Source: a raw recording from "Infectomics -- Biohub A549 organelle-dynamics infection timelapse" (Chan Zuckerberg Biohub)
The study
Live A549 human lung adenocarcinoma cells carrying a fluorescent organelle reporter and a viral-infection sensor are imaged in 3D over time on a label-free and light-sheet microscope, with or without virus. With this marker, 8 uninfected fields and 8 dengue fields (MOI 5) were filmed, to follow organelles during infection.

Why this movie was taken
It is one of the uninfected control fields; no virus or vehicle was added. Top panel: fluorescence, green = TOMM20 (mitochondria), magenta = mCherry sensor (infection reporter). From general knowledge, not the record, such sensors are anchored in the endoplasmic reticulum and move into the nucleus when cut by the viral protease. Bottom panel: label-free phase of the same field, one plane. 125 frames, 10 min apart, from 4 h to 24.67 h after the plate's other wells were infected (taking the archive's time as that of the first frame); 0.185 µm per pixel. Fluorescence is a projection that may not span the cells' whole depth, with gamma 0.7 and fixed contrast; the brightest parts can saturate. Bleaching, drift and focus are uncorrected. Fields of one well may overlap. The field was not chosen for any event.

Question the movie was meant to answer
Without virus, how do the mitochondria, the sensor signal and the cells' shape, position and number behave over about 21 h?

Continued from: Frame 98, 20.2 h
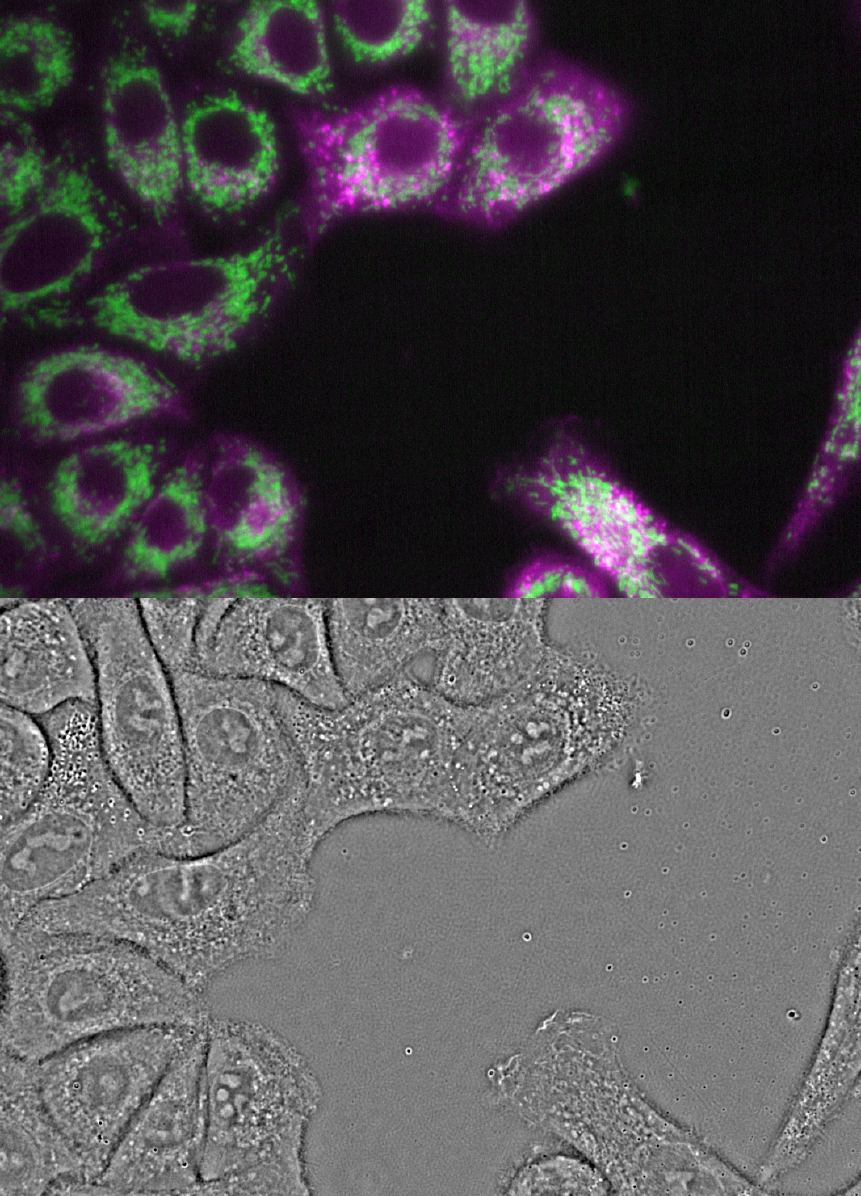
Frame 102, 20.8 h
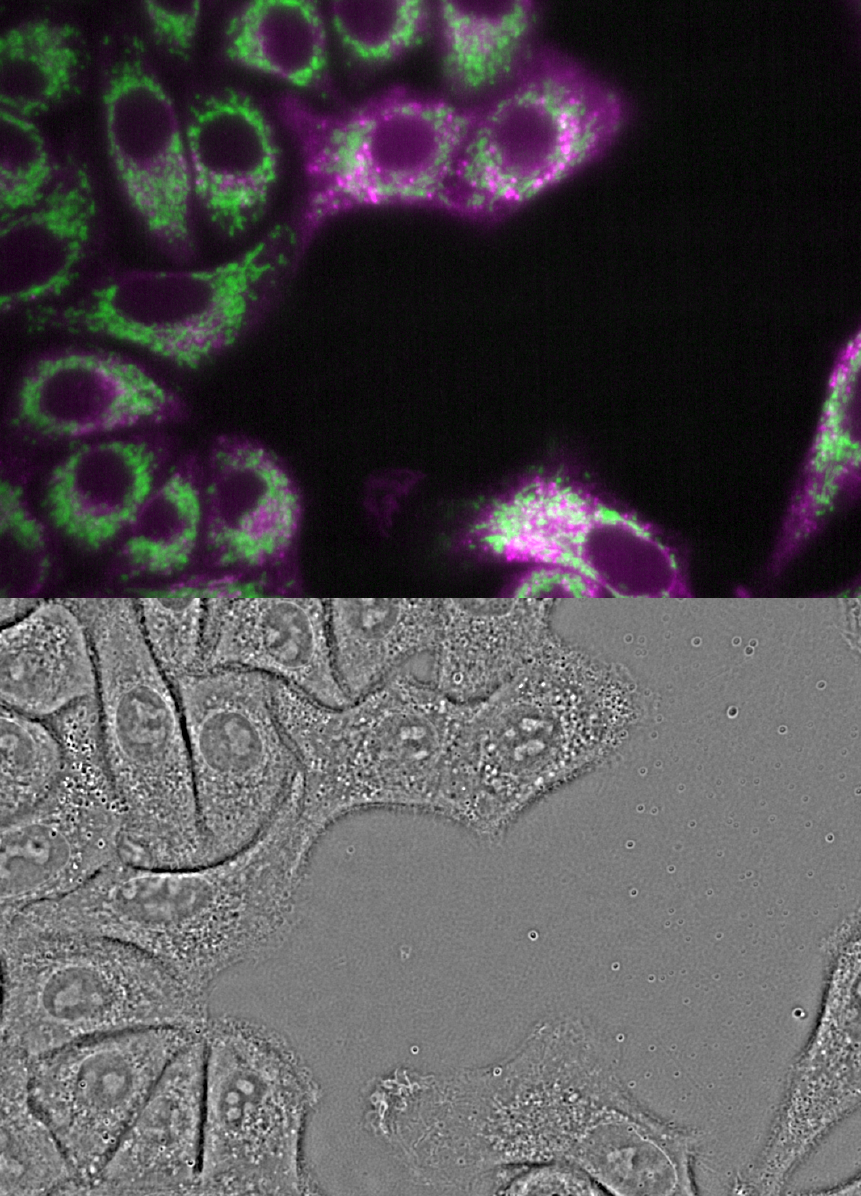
The migrating cell at the lower border turns its front toward the lower island and pulls its rear along. At 20.2 h its fan ruffled at two places. From 20.3 h the side facing the island extends into a long, thin lamella with a ruffled tip, while the other lobe becomes smooth and quiet, as if one site of actin assembly, probably Rac-driven, had outcompeted the other. The faint sensor patch ahead of the cell is this folded tip, not a fragment: phase shows continuous lamella between them, probably too thin to give much signal.

The mitochondria follow later. Threads probe both lobes until 20.7 h, then the dense mass swings toward the new front, leaving most of the lamella without them. Meanwhile the nucleus advances and the narrow rear shortens and rounds, opening space from the spindle cell's tip, which suggests rear contraction and release.

The bright pair and lower-island daughters change little; no division or death is visible.

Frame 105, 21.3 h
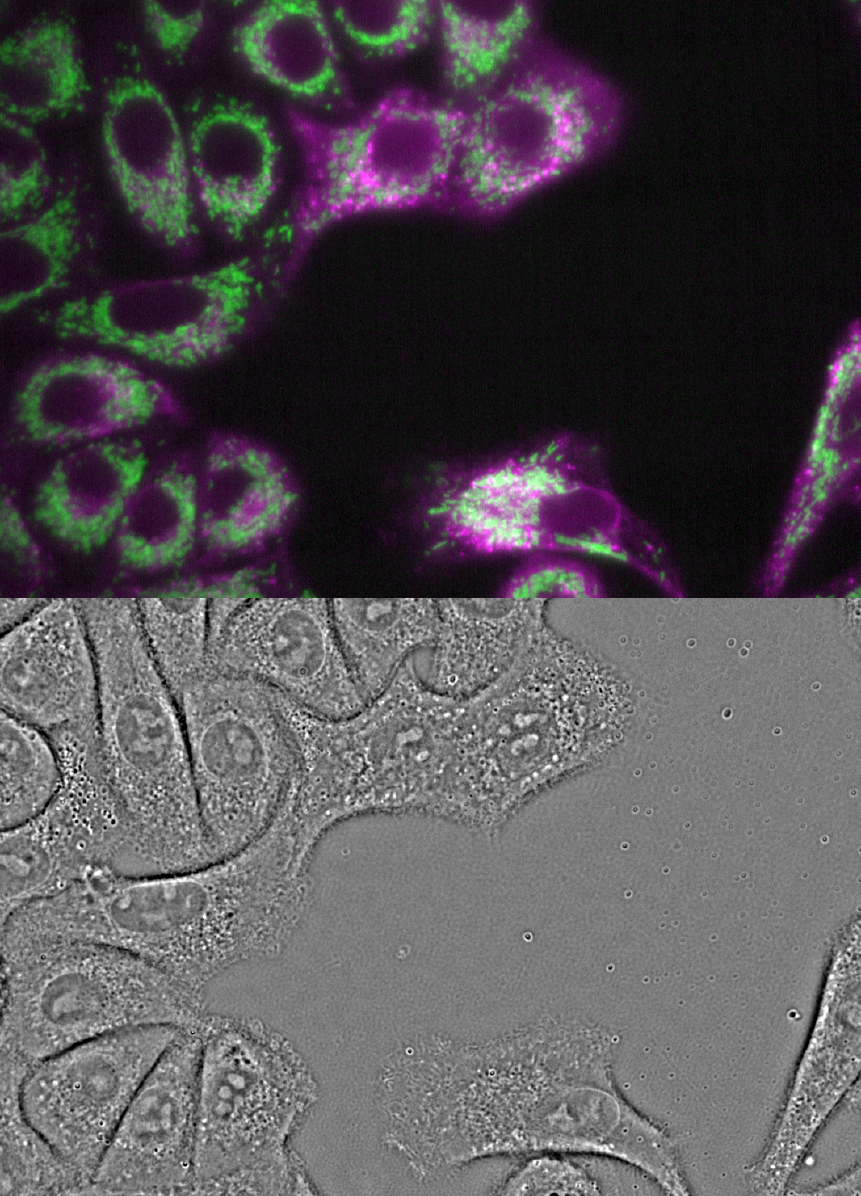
The migrating cell pauses its front and lets its body catch up. The edge facing the lower island barely advances; its folded ruffle shifts sideways along the lamella at 21.0 h and is gone by 21.2 h, while the nucleus and mitochondrial mass keep moving forward. The rear, meanwhile, narrows into a tail, probably still adherent while actomyosin pulls the body ahead.

The second lobe persists and merges into one broad fan, with mitochondrial threads and sensor entering it by 21.3 h. That weakens my earlier suggestion that one actin site had outcompeted the other. More likely, activity shifts along a shared front. Mitochondria remain mainly ahead of the nucleus, with a separate bundle beside it toward the tail.

Sensor now outlines this nucleus as a thin rim around a darker interior, as expected for reticulum continuous with the nuclear envelope and against marked sensor release.

A folded, phase-bright body forms where cells meet above the leading-edge cell, perhaps a local ruffle. The bright pair stays joined, and no division is visible.

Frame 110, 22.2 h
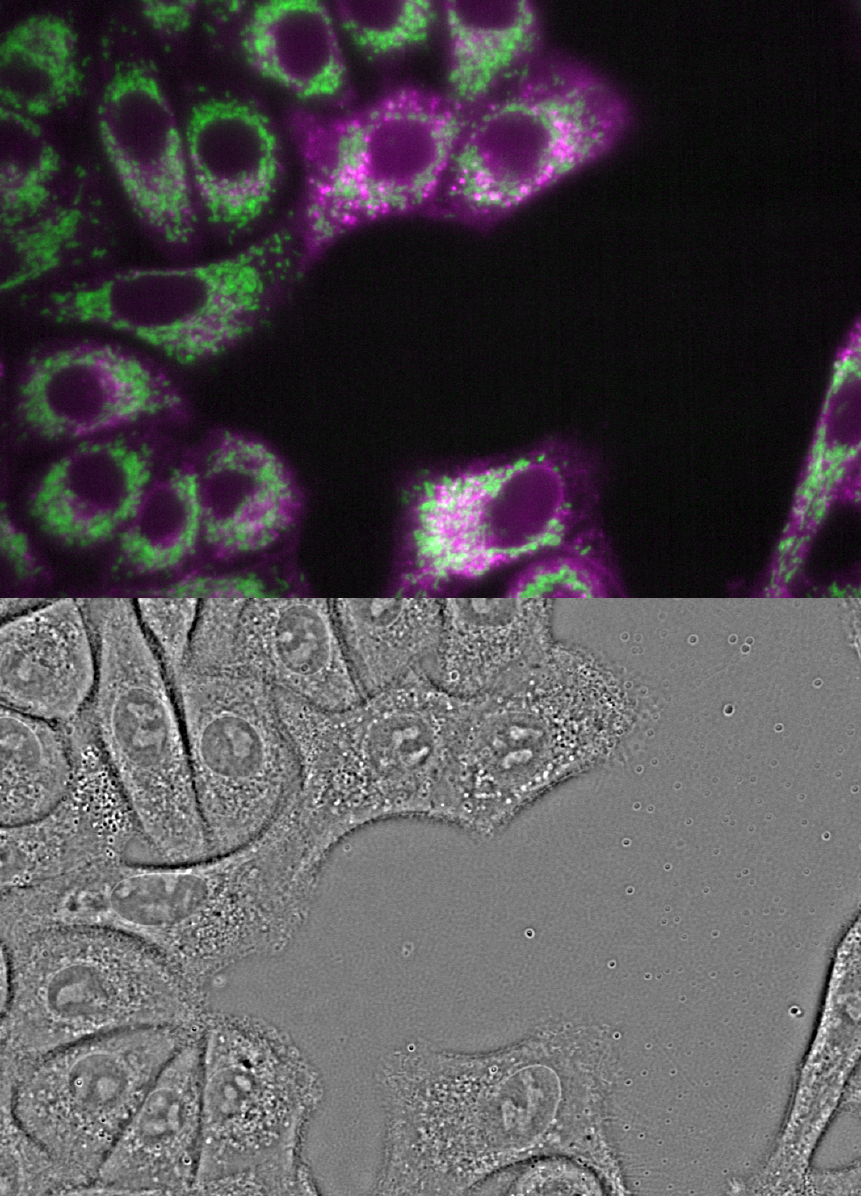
The migrating cell trades its front-to-rear shape for a broad, nearly four-sided one. Its front toward the lower island barely advances, while the tail thins and its mitochondrial bundle draws back beside the nucleus by 22.0 h. As the tail fades, the rear side spreads into a thin, ruffled lamella, faintly marked by sensor. Tail release and renewed protrusion at several edges probably weaken its polarity, and growing contact with the rounded neighbour below may contribute.

Its nucleus turns and shifts away from that neighbour. Most mitochondria remain dense on the island-facing side, while slim arms now embrace the nucleus, so the organelles keep an asymmetry that the outline has largely lost. The sensor rim becomes less distinct, but the nuclear area shows no convincing rise.

In the leading-edge cell, the folded body seen at 21.3 h gives way to vacuole-like granules beside the nucleus. They might be ruffle membrane taken up by macropinocytosis, but no uptake is resolved, and similar granules sat beside this nucleus hours earlier. Above the bright pair, a small remnant of the gap persists between the neighbours. No division or death is seen.

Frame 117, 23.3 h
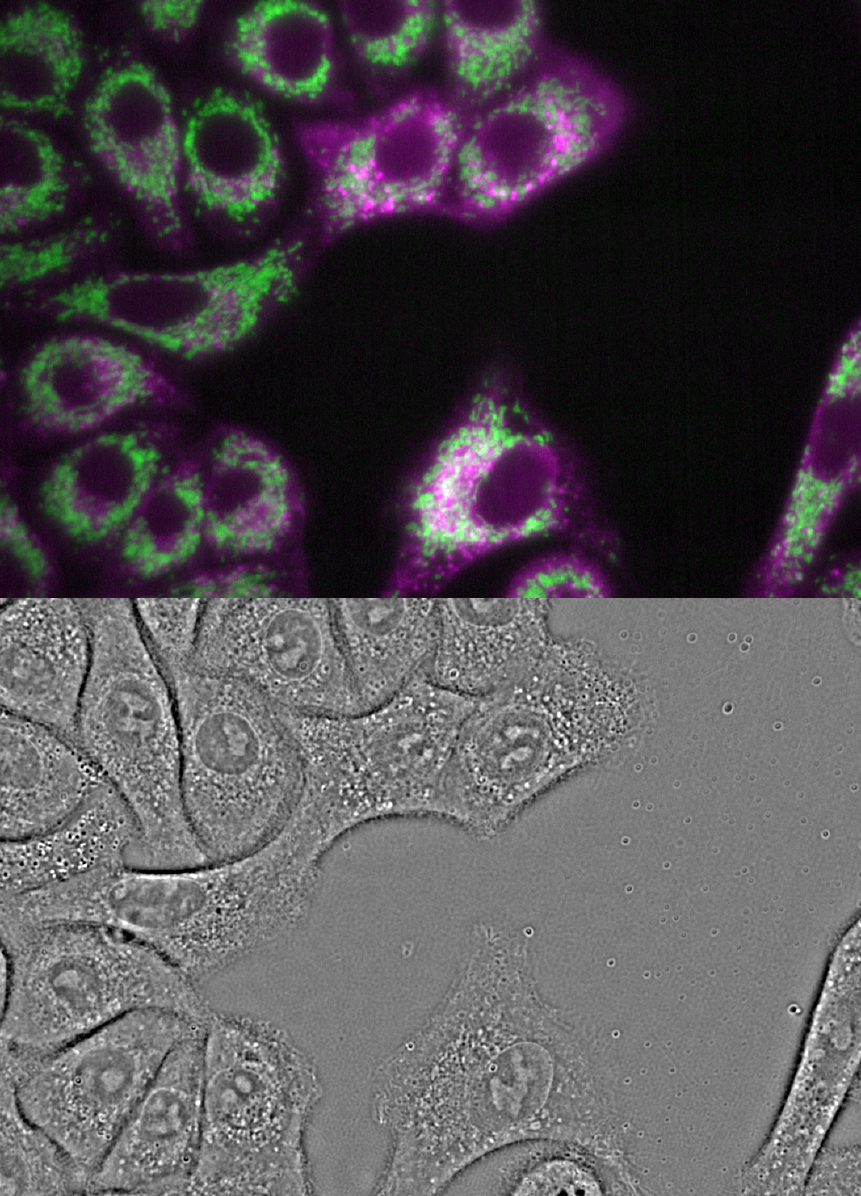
The migrating cell regains a single front, but now aims it into the open space toward the bright pair. A small ruffle appears at its island-facing corner at 22.3 h. By 22.5 h a curled lobe stands on the upper edge, and by 22.7 h it has extended on a narrow stalk, probably by local branched actin assembly. The stalk is longest at 22.8 h and broadens by 23.0 h, after which it lengthens no further as the cell becomes triangular. Faint sensor marks the lobe first; the first mitochondria enter the stalk's base at 22.7 h and thread up it by 22.8 h, 10–20 min after the lobe rose, and the dense mass moves up alongside the nucleus. This is the same order as before: protrusion first, organelles second, probably along microtubules reaching into the new front. The nucleus stays behind, without a clear rise in sensor.

The rounded neighbour below gains a sharper border, perhaps by thickening, but is mostly out of view. Deep in the island, a cell spreads against its granule-rich neighbour. The bright pair stays joined; no division or death is seen.

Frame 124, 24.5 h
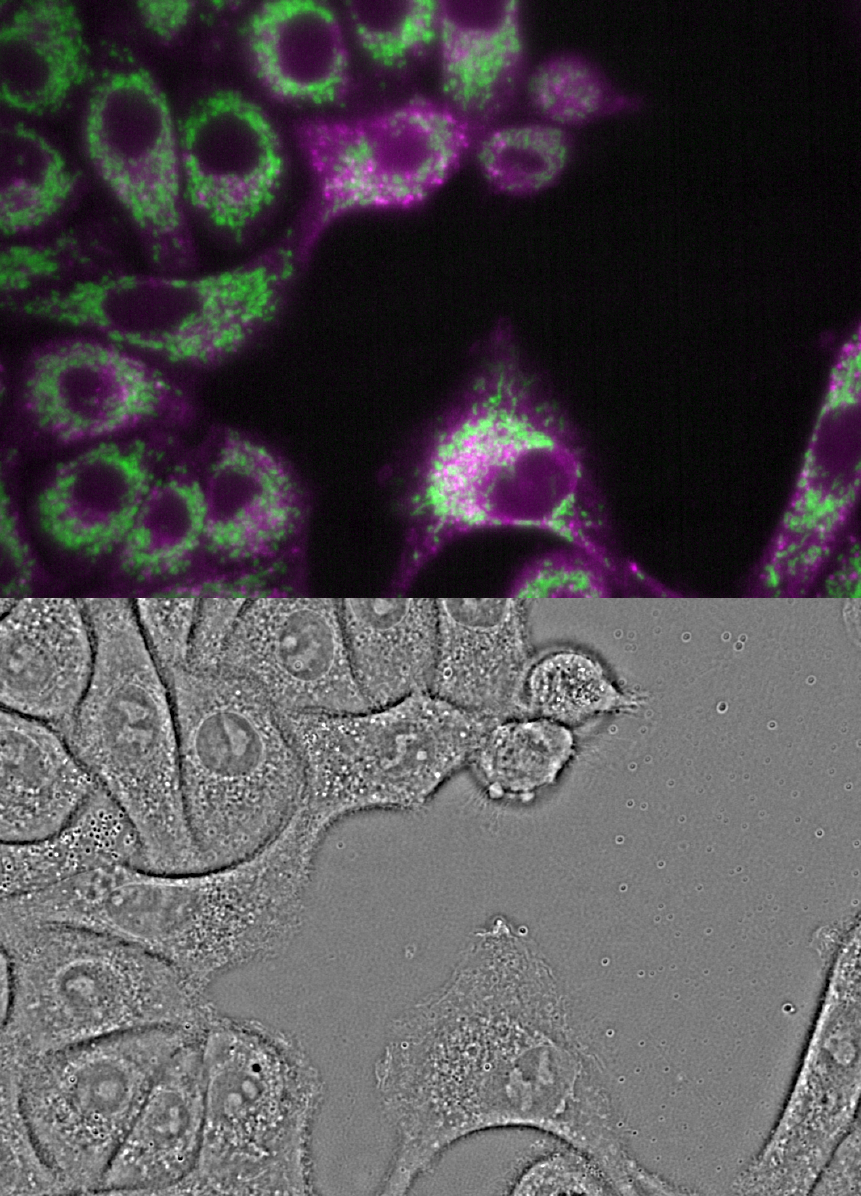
The outer cell of the bright pair divides, after nearly 20 h in view without dividing and about 16 h fully spread. If the pair were newborn sisters at the start, that roughly fits one A549 cell cycle, although its sister stays spread. The cell keeps a clear nucleus to 23.7 h; the outline fades at 23.8 h, and by 24.0 h it pulls in its margin as mitochondria and sensor puncta invade the nuclear area, probably around envelope breakdown. It is rounded by 24.2 h, and two daughters with separate mitochondria stand there by 24.5 h. Retraction fibres hold the upper one, while small blebs on the lower suggest strong cortical contraction. Both look dimmer than the spread mother, perhaps because rounding lifts them out of the projected depth, which weakens my suggestion that thickness makes compact cells brighter.

The migrating cell advances little. Its mitochondrial threads draw back from the upper lobe around 24.0 h and reach into it again by 24.3 h, while an arm carrying sensor and mitochondria extends around the neighbour below.

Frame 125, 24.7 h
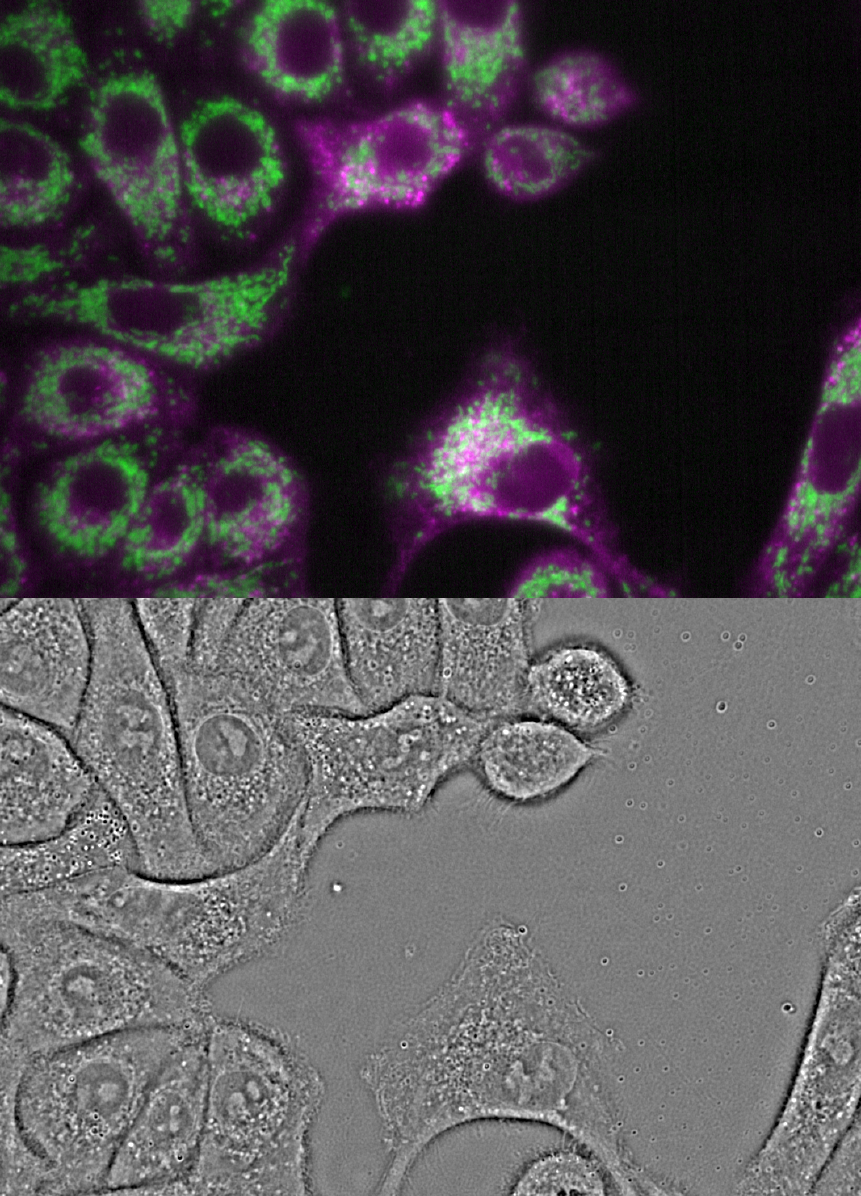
The new daughters are leaving cytokinesis and starting to respread, each in its own way. Within 10 min the lower one loses its blebs, as cortical tension probably eases, and draws out a point toward open substrate, with mitochondria reaching its base. The upper one loses most of its visible retraction fibres and stays rounded. Sensor appears over the lower daughter's central area; soon after mitosis this could be reticulum around a re-forming nucleus, so it does not show cleavage.

The migrating cell's upper tip flattens as its fold disappears, while its island-facing corner spreads with a ruffled edge and a faint patch of mitochondria. Activity is again shifting between fronts.

Across the film, uninfected cells go through eight probable divisions, with no death seen; one further cell probably rounds for mitosis at the field's border, where its division would be hidden. Mitochondria fragment or scatter at mitosis, then rebuild networks. Sensor varies widely between cells, but its nuclear level stays at about a third of the cytoplasmic level in the bright pair and does not accumulate in interphase nuclei, giving the baseline for judging infection.

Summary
These uninfected A549 cells cycle between spreading, moving and dividing while their microtubules, actin and adhesions reposition the organelles. At 4.0 h, thread-like mitochondria surround dark nuclei at the island's edge, and a sensor-bright pair, perhaps recent sisters, meets at a narrow link. The pair flattens and joins the island by 8–9 h. Eight probable divisions follow, completed at about 5.7, 8.5, 9.2, 14.0, 14.8, 17.3 (two cells) and 24.5 h; the first two are partly cut off by the field's borders. A further cell probably rounds for mitosis at the upper border near 11.5 h. In the divisions seen most clearly, cells round within 20–30 min and scatter their mitochondria, and the daughters respread over about 1–3 h as mitochondria ring the new nuclei.

From 19.2 h a cell beside the free space migrates by a fan-shaped front. It releases its tail by 22.2 h, loses most of its polarity, then re-polarises toward the bright pair by 23.0 h. Each time, the thin protrusion comes first and mitochondria follow, probably along microtubules. No death is seen.

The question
The movie answers this partly. Cell number rises from about a dozen to about twenty visible cells, through division and entry across the borders, and crowding makes island cells more compact and polygonal (4.0, 12.0, 24.7 h). Edge cells protrude and withdraw, while one cell migrates (20.2–24.7 h). Mitochondria stay mostly perinuclear networks, reorganised by mitosis and migration, but their fragments become shorter and rounder late (aspect ratio falling from about 2.0 to 1.8 across the field). Sensor stays mainly cytoplasmic and varies greatly between cells. Diffuse signal overlies the nuclei of bright cells from about 6 h, at about a third of the cytoplasmic level, without a rise to 23 h; in a dengue field of the same experiment many nuclei have filled by 8 h and most outshine their cytoplasm by about 12 h. This agrees with a similar reporter, which entered nuclei from about 8 h of dengue infection and not in uninfected cells (PMC9640912). Projection, uncorrected bleaching and focus, and the single field limit this baseline.

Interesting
1. Daughters of the lower-island divisions (14.8 and 17.3 h) differ in sensor. After the first, one holds about twice the other's signal with similar TOMM20, and puncta already lay on its side of the rounded mother. Division may therefore share reticulum or sensor-rich puncta unequally, producing cell-to-cell variation. I am moderately confident, since thickness matters. Measuring volume-integrated sensor in sister pairs from the 3D stacks, with an independent reticulum marker, would test this.

2. In the migrating cell, mitochondria enter new fronts after protrusion (20.3–20.8 h; again 10–20 min behind the lobe at 22.5–22.8 h). The order is fairly clear, but it comes from one cell. Protrusion may therefore start without local mitochondria, which might then help stabilise it. Tracking both across many cells, and blocking Miro1-dependent transport or microtubules, would separate cause from consequence.

3. Mitochondria shorten with time without virus. In the leading-edge cell, long threads persist to about 18 h and give way to shorter, more granular ones from about 20 h; a second uninfected field of the same well shortens even more, and a dengue field drifts the same way. The image does not lose sharpness as this happens, so focus alone is an unlikely cause, but crowding, metabolism and light exposure remain open. Segmenting 3D stacks in fields with differing density and light dose, plus an unimaged control, would distinguish these. It matters because virus might be blamed for the same change.

